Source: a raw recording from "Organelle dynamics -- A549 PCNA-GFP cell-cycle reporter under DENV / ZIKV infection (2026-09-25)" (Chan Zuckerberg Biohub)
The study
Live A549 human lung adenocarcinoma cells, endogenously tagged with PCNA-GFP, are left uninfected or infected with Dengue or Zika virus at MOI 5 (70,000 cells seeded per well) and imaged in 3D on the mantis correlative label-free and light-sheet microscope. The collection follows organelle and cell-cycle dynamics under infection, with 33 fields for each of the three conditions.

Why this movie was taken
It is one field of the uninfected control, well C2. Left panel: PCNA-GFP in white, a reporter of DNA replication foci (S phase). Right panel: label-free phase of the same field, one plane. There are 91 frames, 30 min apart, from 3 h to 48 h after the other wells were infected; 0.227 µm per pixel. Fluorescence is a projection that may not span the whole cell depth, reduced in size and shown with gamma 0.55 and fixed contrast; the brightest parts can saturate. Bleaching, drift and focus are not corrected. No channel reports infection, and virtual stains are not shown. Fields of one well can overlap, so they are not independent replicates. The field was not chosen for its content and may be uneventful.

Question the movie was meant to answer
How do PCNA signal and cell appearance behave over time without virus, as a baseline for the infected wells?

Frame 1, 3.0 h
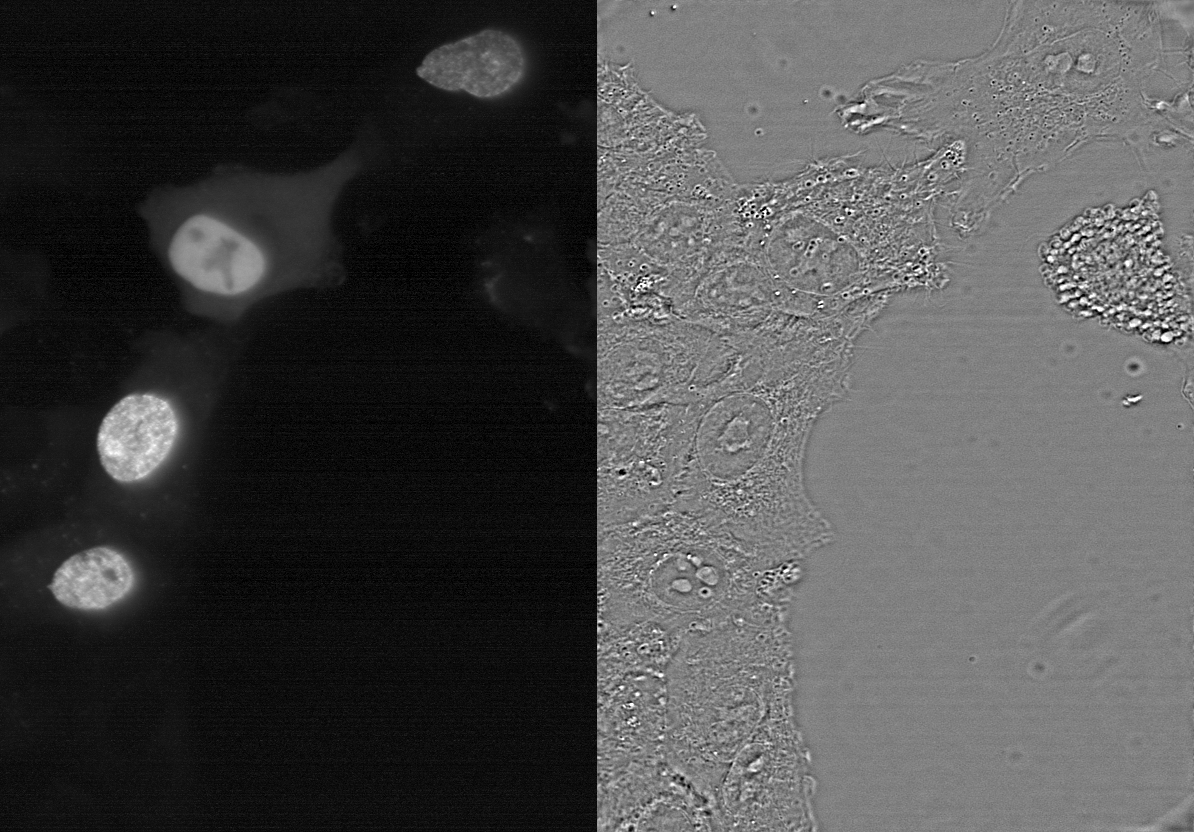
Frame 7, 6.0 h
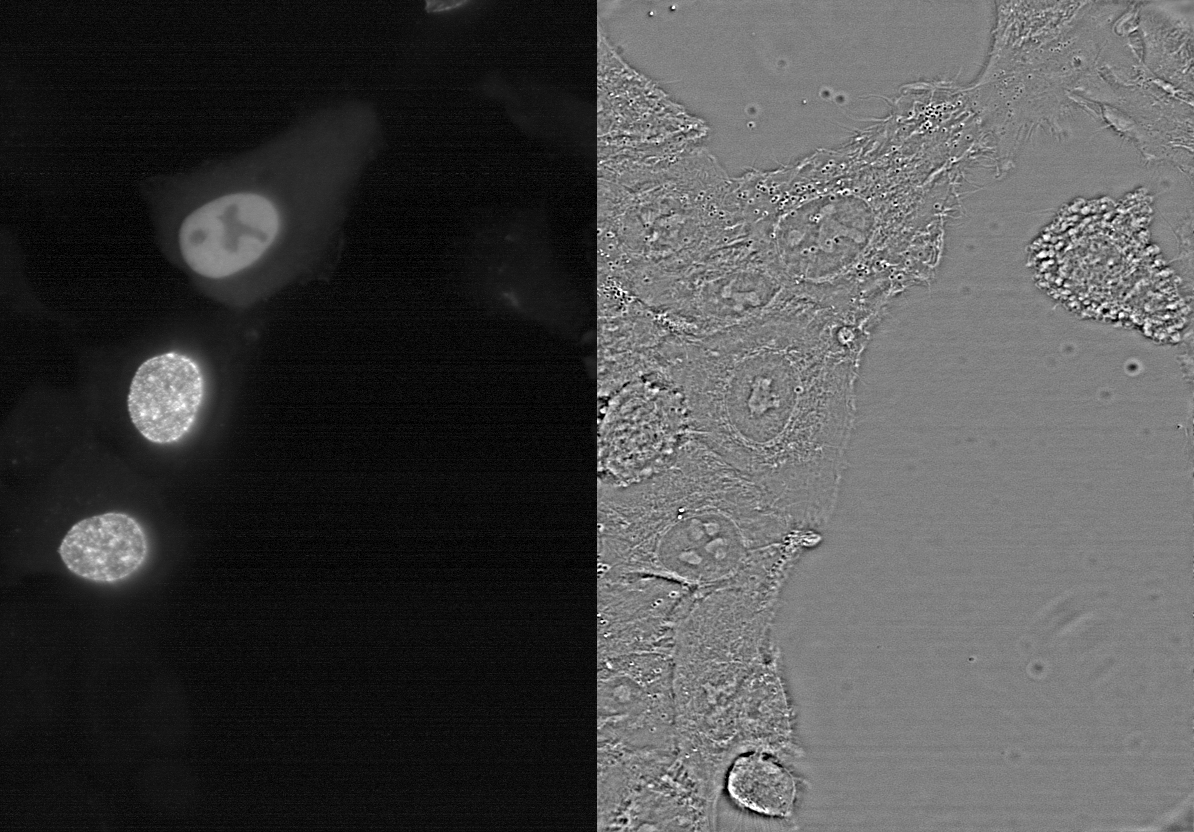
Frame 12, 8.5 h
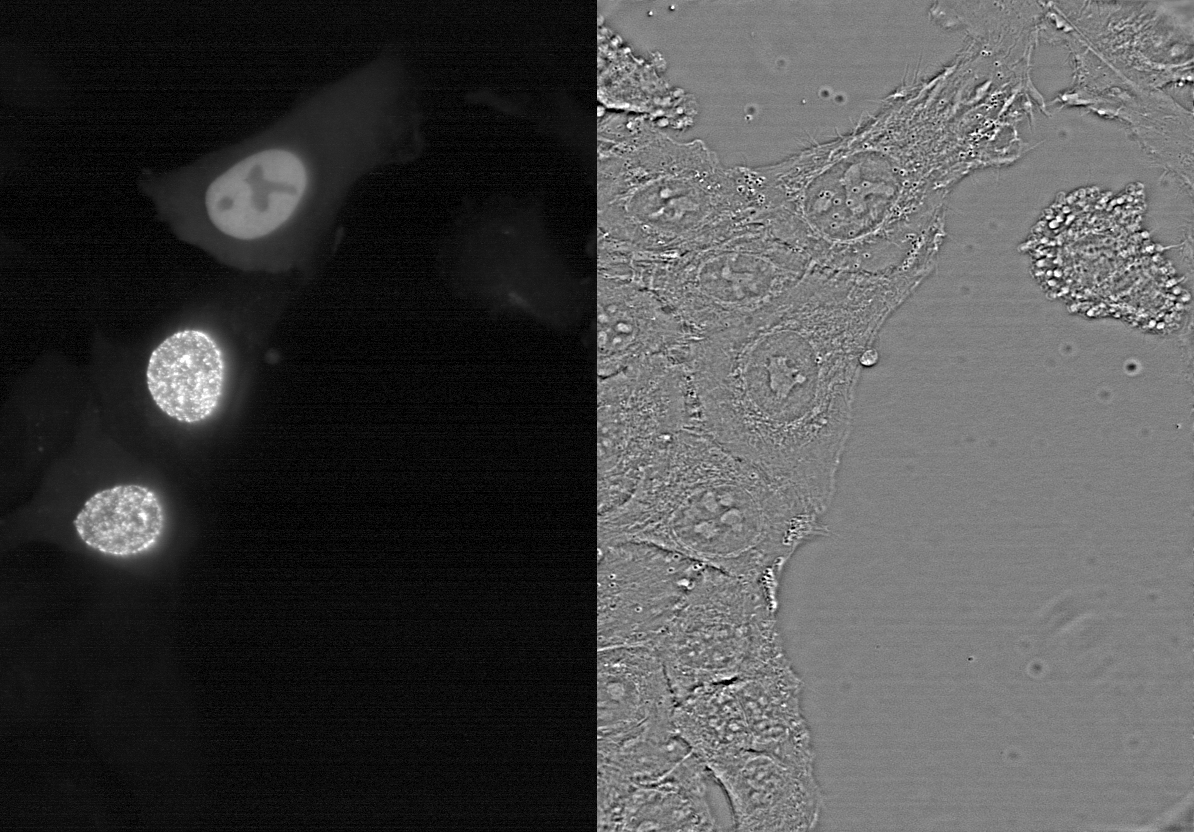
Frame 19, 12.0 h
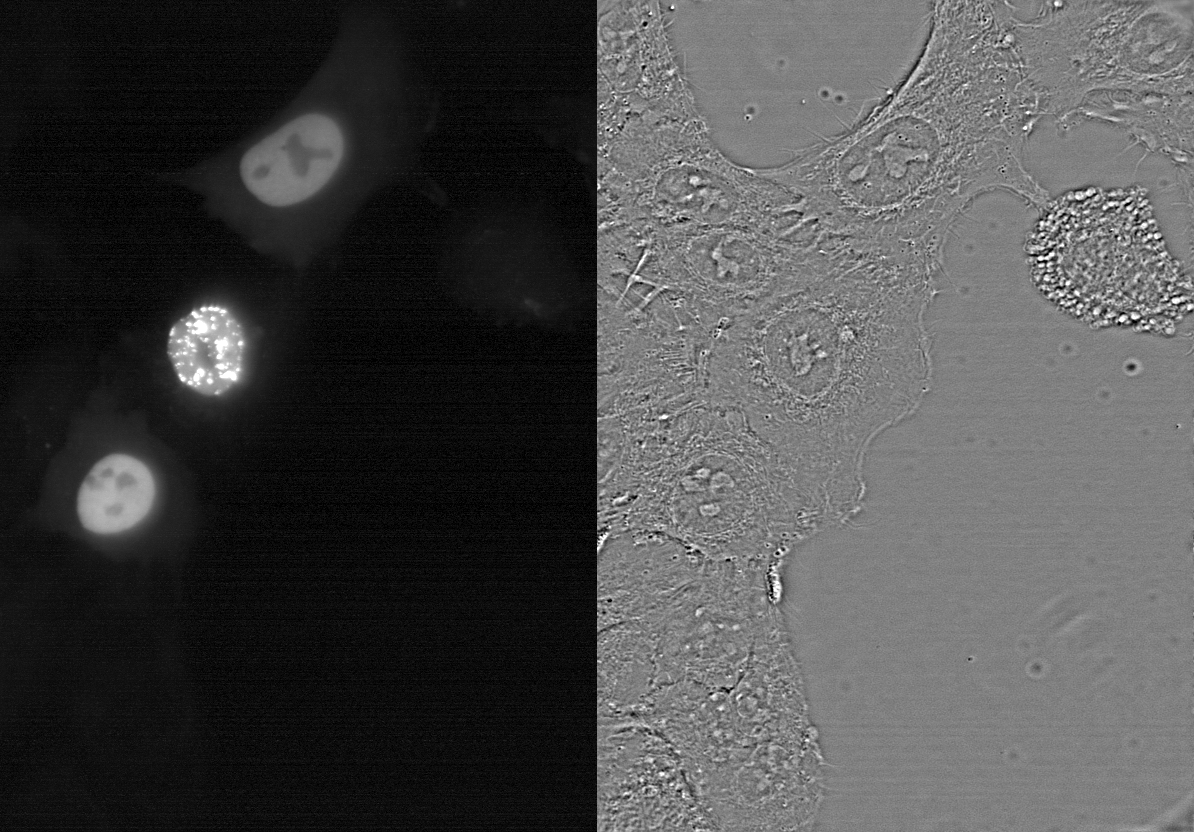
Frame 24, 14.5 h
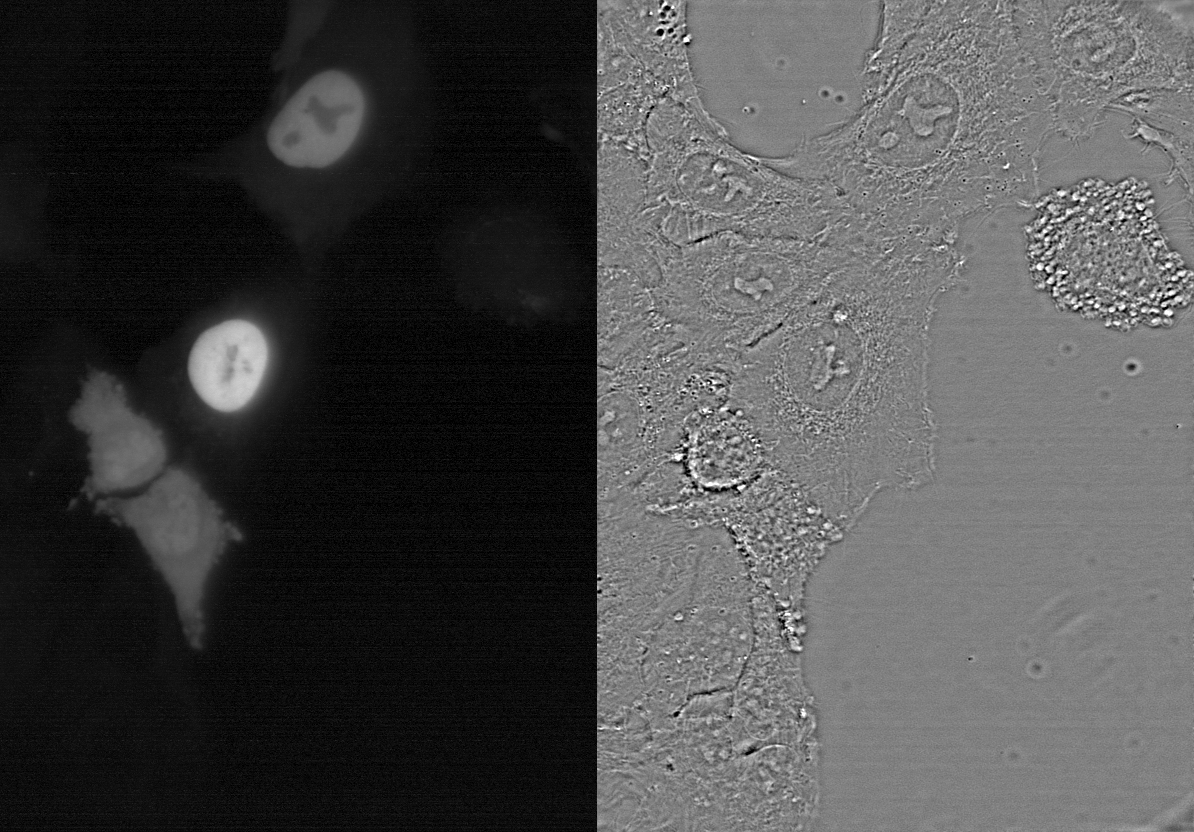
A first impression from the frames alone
The giant nucleus may be a post-mitotic tetraploid-type cell in a long G1, not a stalled G2. Seen: from 3 to about 13 h this cell has obvious cytoplasmic PCNA around a smooth nucleus. The cytoplasmic signal then fades to almost nothing by 20-30 h, well before foci appear at 32 h. S phase then runs in normal order for about 15 h and ends smooth by 48 h. Every daughter whose birth is seen here also starts with bright cytoplasmic PCNA, whereas the pair in S/G2 has much less. The fading therefore resembles slow ageing after a mitosis just before the movie. With one nucleus about twice the area of known G1 nuclei, mitotic slippage or failed cytokinesis would explain it, and A549 is p53 wild type, which can delay tetraploid G1 cells. Inference: this is a different history from re-replication out of G2. Thinning as the cell spreads could also dim the cytoplasm.

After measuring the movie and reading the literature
Big-nucleus cell replicates late; its origin is unseen
One uninfected lung-cancer cell, with a nucleus about twice the usual pre-replication size, went at least 28 hours without visible DNA copying and then completed one S phase; its fading cytoplasmic PCNA, exaggerated by uneven light and cell spreading, cannot show whether it came from a failed division, an ordinary division of a large cell or a skipped division.

The decisive tests cannot be run: there is no DNA, centrosome or G2 marker, no 3D stack and no film before 3 h. The claim concerns one cell in one movie; none of five other movies shows the same history.

That cell has a single smooth, large nucleus, shows no replication foci from 3 to 31.5 h, then runs one ordered S phase that ends by 47 h. Just before S its nucleus measures 360 um2, larger than all 15 other tracked nuclei entering S (148-221 um2). Extra DNA is a fair inference. Early on, however, its size is near that of replicated nuclei: G2 nuclei span 178-318 um2.

The reader read fading cytoplasmic PCNA as ageing after a mitosis. The cytoplasm-to-nucleus ratio does fall, from 0.15 to 0.06. At the start it exceeds 13 of 14 ordinary G2 cells, and 15 of 16 newborn daughters begin at 0.31-0.43. This favours an earlier mitosis.

Several measurements go against it. One G2 cell reads 0.168. Two daughters here hold 0.17-0.31 for 20-30 h, so the ratio is not a clock. The giant enters S at 0.057, below 14 of 15 other cells. And 'almost nothing' is overstated: the cell moves into dimmer light at the top of the field and spreads. With corrections, integrated cytoplasmic PCNA falls by about 20-60%, and its share of the total from about 0.15-0.17 to 0.12-0.15, or to 0.08-0.09 with another background. The projection may omit depth, the late cell is cut by the frame and the illumination fit is loose, so these data could produce much of the fade. They could not produce the foci or the nuclear size.

Failed mitosis is only one route. Slippage is reported to deform nuclei and failed cytokinesis to leave two (PMC13672370); this one is single with solidity 0.98-0.99. Another giant in the well divides, though its daughters could not be measured. The long wait needs no tetraploid checkpoint: three of four daughters followed in this field also show no S for 30-34 h.

I give ordinary division of a large parent 43%, G2 exit and endoreplication 30%, failed mitosis 15%, stalled G2 7%, fusion 5%. The nearest opened work, PMC12871375, follows such waits from birth in drug-treated cells. What remains new is one untreated A549 example whose origin is unknown.

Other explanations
1. G2 exit to a 4N G0-like state, then endoreplication (about 30%). FOR: early size is within or slightly above replicated nuclei; one smooth nucleus; G2-like C/N before S. AGAINST: starting C/N is above 13 of 14 G2 cells; no CDK or cyclin readout.
2. Stalled G2 with direct re-replication, no G1-like reset (about 7%). AGAINST: normally ordered whole-nucleus S after at least 28 h without foci.
3. Mitotic slippage (about 8%, within the 15%). FOR: single nucleus. AGAINST: slippage nuclei are reported as irregular in RPE-1 and other lines (PMC13672370); solidity here is 0.98-0.99. That is a comparison across cell lines, not a test.
4. Failed cytokinesis (about 7%, within the 15%). AGAINST: usually binucleate (same paper); one nucleus is seen from the first frame.
5. Ordinary division of a large parent (about 43%). FOR: 1 other giant in the same well divides. AGAINST/untested: its daughters' nuclear areas could not be measured, so daughters of this size are not demonstrated.
6. Cell or nuclear fusion before filming (about 5%): neither seen nor excluded.
7. Artefact as a major contributor to the size of the fade (likely, overlaps all the above): illumination fall-off, spreading, frame cut-off. It does not create the foci or the nuclear size. Bleaching is not the main cause, since nuclear signal later rises.

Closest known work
Nearest opened: PMC12871375 (passages): PCNA with CDK2/CDK4 sensors in drug-treated MCF7/T47D; G2 exit or mitotic slippage leads to polyploid G0, then some cells make a second S phase after highly variable delays. Same: long focus-free wait, then S without an intervening division. Differs: drugs, breast lines, histories seen from birth. What is left as new: one untreated A549 example of a focus-free wait and S phase in a large nucleus, with its history unseen.
PMC10338338 (opened, passages): CDK4/6 or mitogen loss gives 4N G0-like cells from S/G2. Supports the G2-exit rival; induced, mainly MCF-10A.
PMC13672370 (opened, passages): slippage deforms nuclei, cytokinesis failure gives binucleate cells, endoreplication keeps shape normal. Induced, mainly RPE-1.
PMC5464964 (opened, passages): endogenous PCNA reporter; PCNA enters cytoplasm at nuclear envelope breakdown and falls in quiescence. The passages read do not use cytoplasmic fading as a G1 clock.
Abstract only, not opened: PMC12316910 (G2 damage gives tetraploid G1 arrest), PMC6199859 and PMC3599314 (induced polyploidy in A549), PMC13147676 (spontaneous genome doubling in mouse fibroblasts).

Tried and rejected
Unlimited whole-cell thresholds leaked into neighbours (3, 5 and 13 h unusable) and were replaced by limited footprints. The raw halving of nuclear PCNA by 20 h was not taken as biology because brightness follows y-position. Some 1.5 h masks cover the whole rounded cell (main 3 and 4) and were excluded. The first G2 list was repeated and truncated; it was replaced by one segment per track (16 tracks, 14 not touching an edge). One of those 14, other2 track 5, may be raised by its bright sister. Daughter nuclei of the other4 giant gave unreliable masks. An other4 pair looked binucleate, but a furrow and then a boundary are seen, so it was not used as a failed-cytokinesis control. An other5 cell first taken for a long G1 was born at about frame 21. Search for cytoplasmic PCNA after mitosis found nothing useful.

